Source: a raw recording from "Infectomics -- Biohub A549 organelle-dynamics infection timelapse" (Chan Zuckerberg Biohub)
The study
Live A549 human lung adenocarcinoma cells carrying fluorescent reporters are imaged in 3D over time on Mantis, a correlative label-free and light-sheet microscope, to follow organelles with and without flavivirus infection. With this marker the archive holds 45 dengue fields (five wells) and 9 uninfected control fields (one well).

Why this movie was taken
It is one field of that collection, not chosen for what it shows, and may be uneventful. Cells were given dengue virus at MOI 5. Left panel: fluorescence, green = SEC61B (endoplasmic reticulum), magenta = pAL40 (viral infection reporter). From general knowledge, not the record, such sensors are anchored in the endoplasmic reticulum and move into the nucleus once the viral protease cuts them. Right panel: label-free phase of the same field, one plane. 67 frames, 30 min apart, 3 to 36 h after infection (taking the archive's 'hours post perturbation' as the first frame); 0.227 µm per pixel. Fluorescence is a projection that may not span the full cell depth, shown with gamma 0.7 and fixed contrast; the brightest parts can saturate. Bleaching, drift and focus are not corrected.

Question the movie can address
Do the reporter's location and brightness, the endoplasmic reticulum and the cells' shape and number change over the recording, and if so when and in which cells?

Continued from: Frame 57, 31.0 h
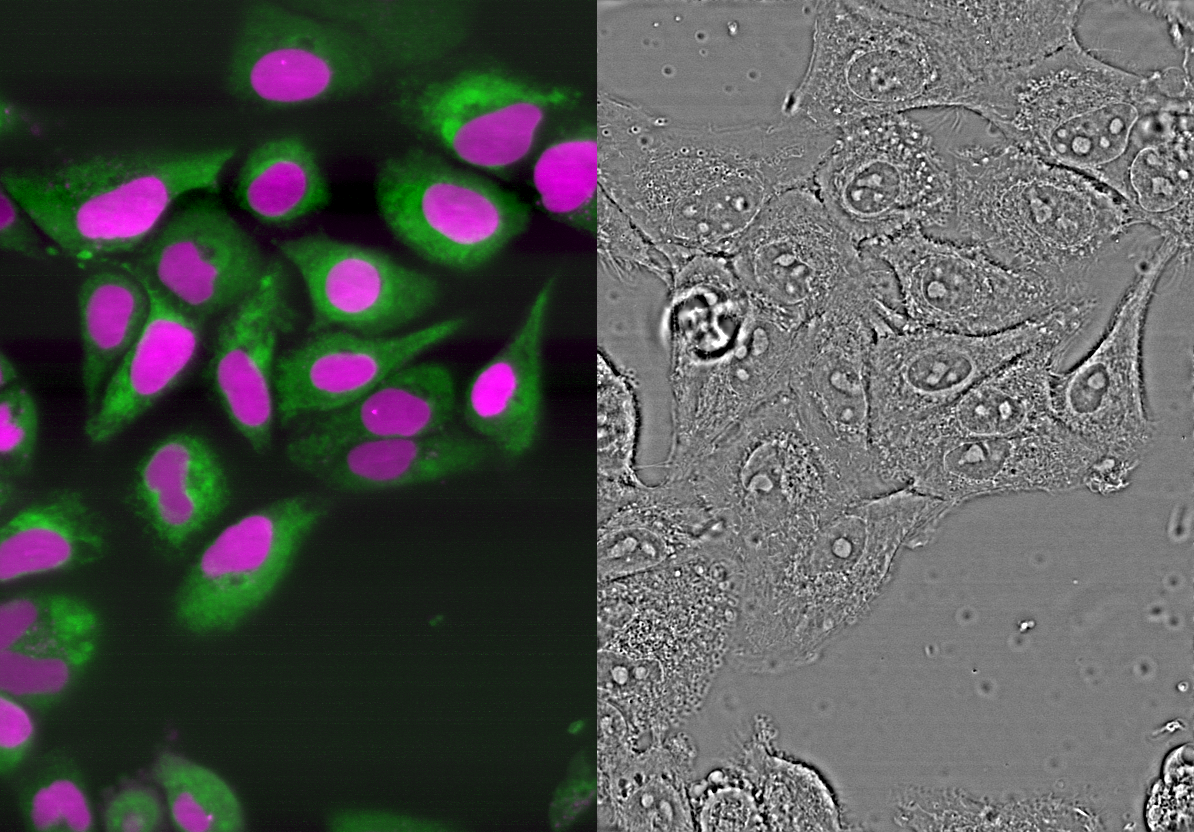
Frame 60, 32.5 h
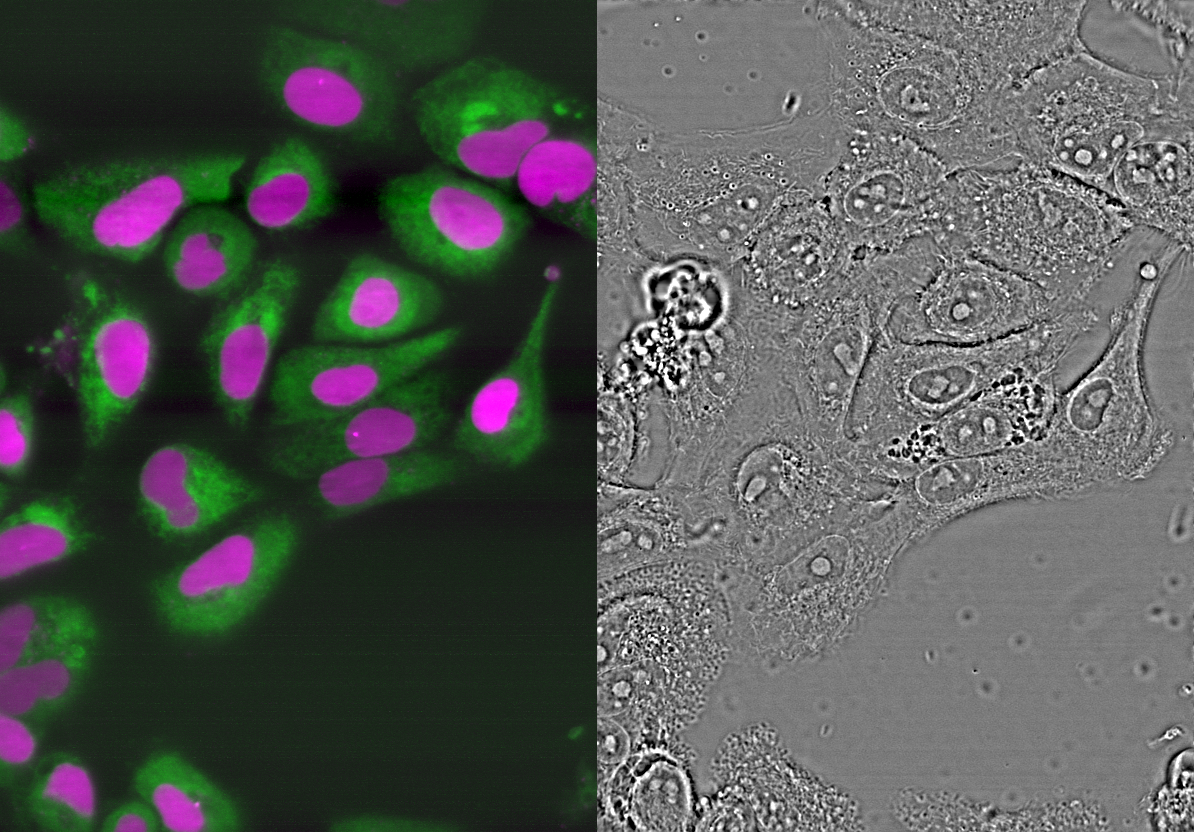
A third cell within the island dies: the daughter of the 25.5 h division that had settled beside the first cell's remains. At 31.0 h it still has a smooth, pAL40-filled nucleus; by 31.5 h only granular, phase-bright debris with dim pAL40 and a few SEC61B fragments is left. The rapid loss of soluble reporter fits apoptosis with early membrane failure, or lytic death. Its sister remains alive at the left edge. A different neighbour, the cell whose nucleus was once heart-shaped, spreads into the vacated space, and its nucleus turns upright beside the debris.

Vacuolation now appears in other cells. In one of the weakly pAL40-positive pair near the right edge, vesicles absent at 32.0 h cluster at both ends of the nucleus by 32.5 h. In the cell with the folded nucleus at the lower edge, vacuoles surround the nucleus from about 31.5 h. Both nuclei stay filled, so, given the earlier recoveries, this need not be lethal.

The small doubtful daughter beside that lower-edge cell gains a small pAL40-filled nucleus within its own rim of ER by 31.5-32.0 h, so delayed mitotic exit now fits better than failure. The right-edge spindle cell carries a small, round pAL40 bleb or fragment at its tip by 32.5 h.

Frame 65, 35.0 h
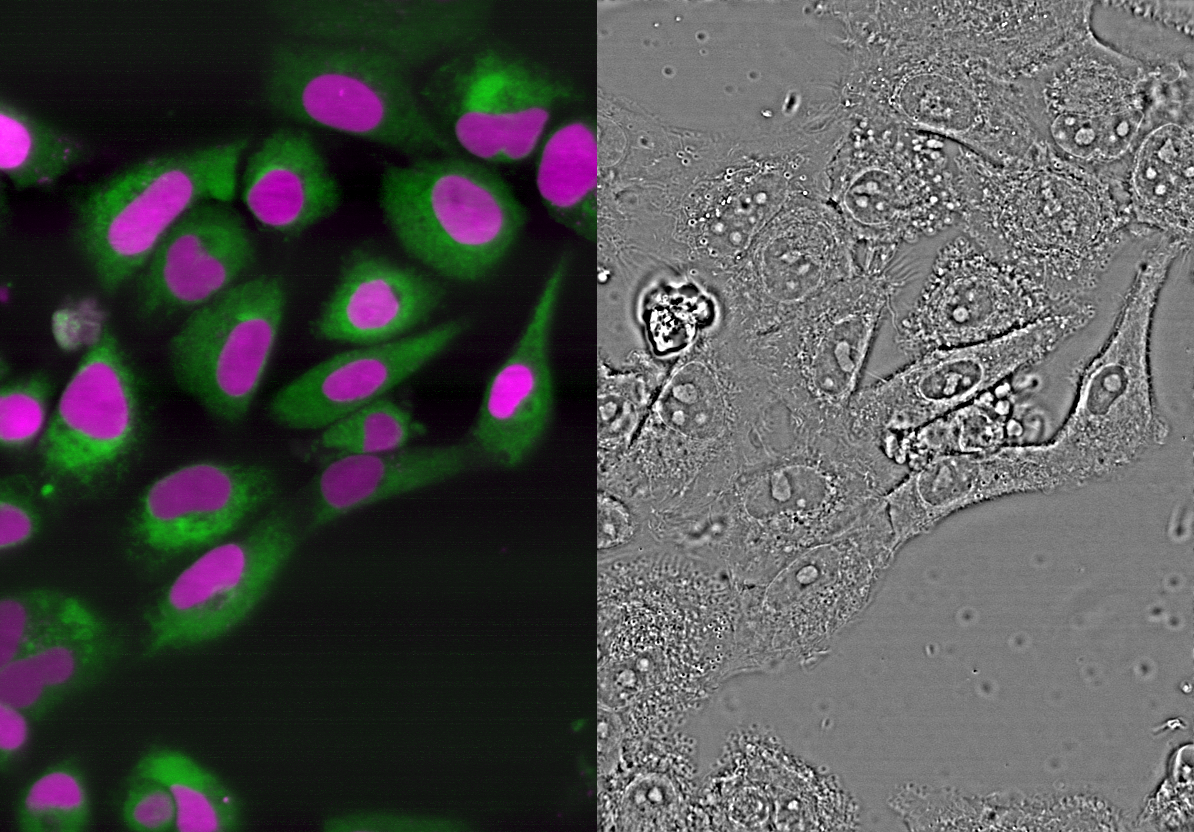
A fourth cell within the island now dies: the one that had begun vacuolating near the right edge, probably one of the sisters born at about 5 h. Its vacuoles enlarge until 33.5 h, then shrink and are gone by 34.5 h, leaving a thin, spread cell. By 35.0 h it has collapsed into phase-bright blebs, with a shrunken nucleus that still holds pAL40. Apoptosis is likely, at a stage before soluble reporter leaks out. Vacuole loss therefore does not guarantee survival, but the lower-edge cell loses its vacuoles over the same hours and stays spread, so vacuolation alone does not predict death.

Fine debris from the third death largely disappears beside the once heart-nucleated neighbour by 34.0 h. Uptake is possible, since some bright material overlaps that cell at 33.5 h, but dispersal is not excluded. The older remains persist; their new signal in both channels could be autofluorescence. The general dimming from 33.5 h also occurs in uninfected fields, so it is not a biological loss.

In the lower cluster, the kidney-shaped nucleus turns and broadens as its ER patch moves beneath it. At the lower edge, the small daughter, with its own ER rim and dim pAL40 nucleus, becomes cupped by its larger sister, whose cytoplasm surrounds it and whose nucleus curves around it. This may be cell-in-cell engulfment, or simply overlap.

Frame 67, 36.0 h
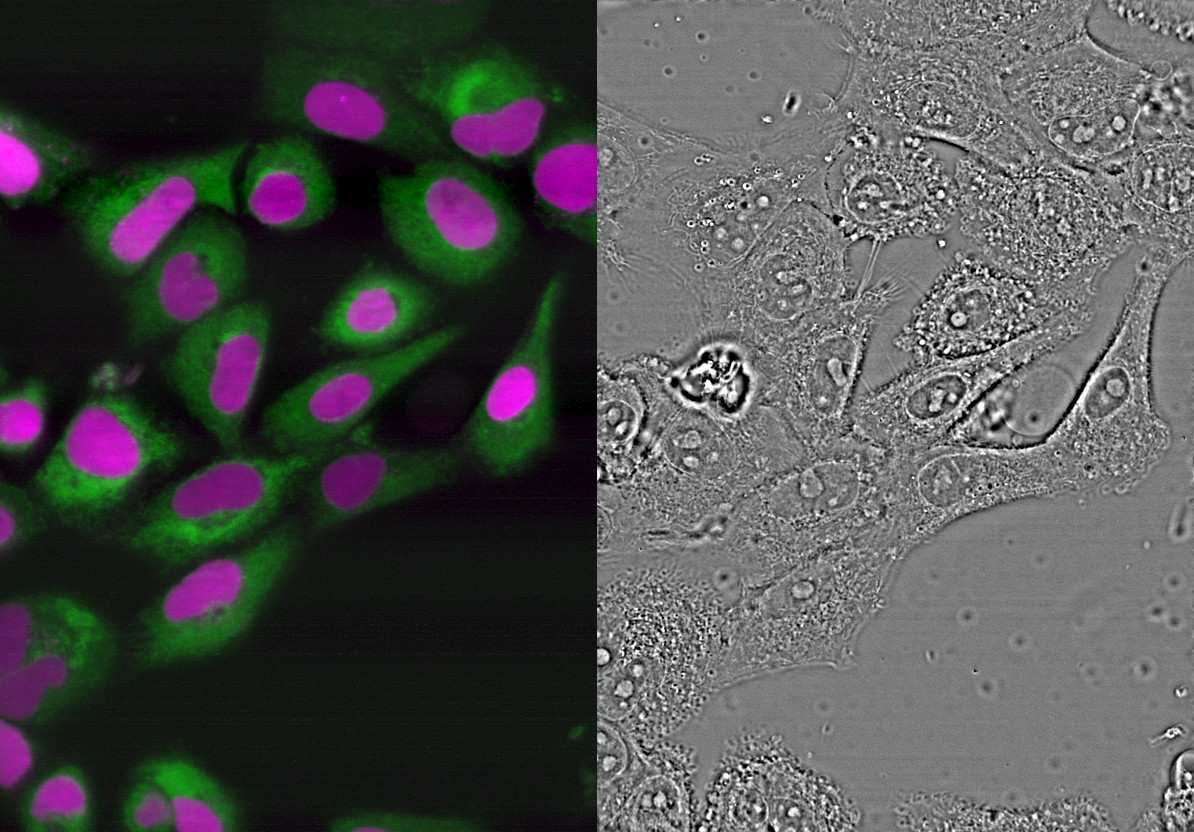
The fourth dying cell passes from blebbing to lysis within half an hour. Its shrunken, pAL40-filled nucleus at 35.0 h is gone by 35.5 h, leaving a small SEC61B remnant beside a large, smooth, phase-clear balloon holding very dim pAL40. By 36.0 h the balloon persists but most of the SEC61B remnant has gone. Water entry through a failing plasma membrane would swell such a bubble, into which soluble reporter leaks and dilutes. Apoptosis followed by secondary necrosis fits, but at this speed primary lytic death is also plausible.

The older remains shift against the once heart-nucleated neighbour and dim, without visible uptake. That neighbour spreads its ER wider. The compact central cell, one of the strong-SEC61B sisters, draws in its margins, a contraction that need not be lethal. The small lower-edge daughter stays cupped within its sister, its dim nucleus still present.

At the end, survivors keep pAL40-filled nuclei and extensive ER, so apparent protease activity long precedes death, which strikes island cells singly. In the uninfected fields examined, nuclei remain dark to the end and no comparable loss of spread cells was seen. That supports a role for dengue in both changes, although those fields come from one well and few deaths are available to compare.

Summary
Dengue makes its proteins at the ER, where viral protease is expected to cut pAL40 and release it into the nucleus. At 3 h, SEC61B-marked ER is continuous and nearly all nuclei are dark, with pAL40 in cytoplasmic puncta and, in a few cells, diffuse reporter. One reporter-rich cell converts first, its nucleus saturating by 10 h as its cytoplasm clears. Clearly filled nuclei in view number about 11 at 10.5 h, 18 at 13.5 h and 21 at 15.5 h; the compact laggard follows by 19.5 h. Dense perinuclear ER patches appear from about 10.5 h, first in daughters of two-nucleus cells, and accompany bent nuclei that repeatedly relax. Cells keep dividing, even with pAL40-filled nuclei (daughters at 16.5, 19, 25.5 and 30.5 h). During mitosis the reporter disperses, then refills daughter nuclei, as expected of soluble, re-imported protein. Four island cells die singly, with collapse first seen at 20.5, 26, 31.5 and 35 h, by probable apoptosis with membrane failure or by lysis; two neighbouring cells at the lower edge probably die at about 19 and 21 h. Most cells survive to 36 h, spread and with extensive ER, so apparent protease activity precedes death by many hours or is tolerated throughout.

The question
The movie answers much of it. Reporter relocation is clear: nuclei are dark at 3.0 h, almost all are filled at 15.5 h, and they stay filled to 36.0 h. Three uninfected fields from one well show no such rise, whereas two dengue fields from other wells do, so dengue is the likely cause and general leak is not; the timing resembles a related sensor, with onset near 8 h and half-maximum near 14 h (PMC9640912). The saturated early cell at 15.5 h is granular remains by 23.5 h. ER changes are local patches, SEC61B globules in one cell from about 22 h and transient vacuole-shaped gaps, without general collapse. Shape changes are mostly reversible. At least 11 divisions are visible against about six deaths, but migration through the field prevents a reliable population count. No comparable collapse of spread cells was seen in the uninfected fields, which supports but does not prove viral killing. Bent nuclei and vacuoles also occur uninfected. Fixed contrast, saturation and a shared drop in fluorescence at about 33.5 h limit brightness comparisons.

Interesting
1. Cells divide after nuclear conversion. Infection, which the uninfected fields make likely, does not block mitosis, and daughters may inherit cleaved reporter, so nuclear signal need not report new cleavage. I am confident of the divisions, less so that each dividing cell is productively infected. Staining for NS3 or double-stranded RNA after tracking, with a cleavage-resistant sensor, would test this.

2. Nuclei curve around dense ER patches and relax as the patches move. This suggests mechanical coupling, perhaps through the centrosome and microtubules. The association is clear but its cause is not: several of these cells were born from two-nucleus mothers and already had lobed nuclei within an hour, and lobed nuclei occur uninfected. Compare lobing by lineage in both conditions, label microtubules, lamin and viral RNA, and depolymerise microtubules.

3. Vacuoles come and go. Small ones appear in two cells at 12-17 h, and large ones surround the nuclei of two sister cells from 28.5 h and resolve by 31 h. Another cell recovers between 31.5 and 34.5 h, whereas one dies at 35 h soon after its vacuoles vanish. Swollen endosomes or macropinosomes are more likely than dilated ER (moderate confidence), and vacuoles in uninfected cells argue against a specific viral effect. Dextran uptake, LAMP1 and Rab5 markers, and PIKfyve or macropinocytosis inhibitors could identify them; tracking many cells would show whether they predict death.

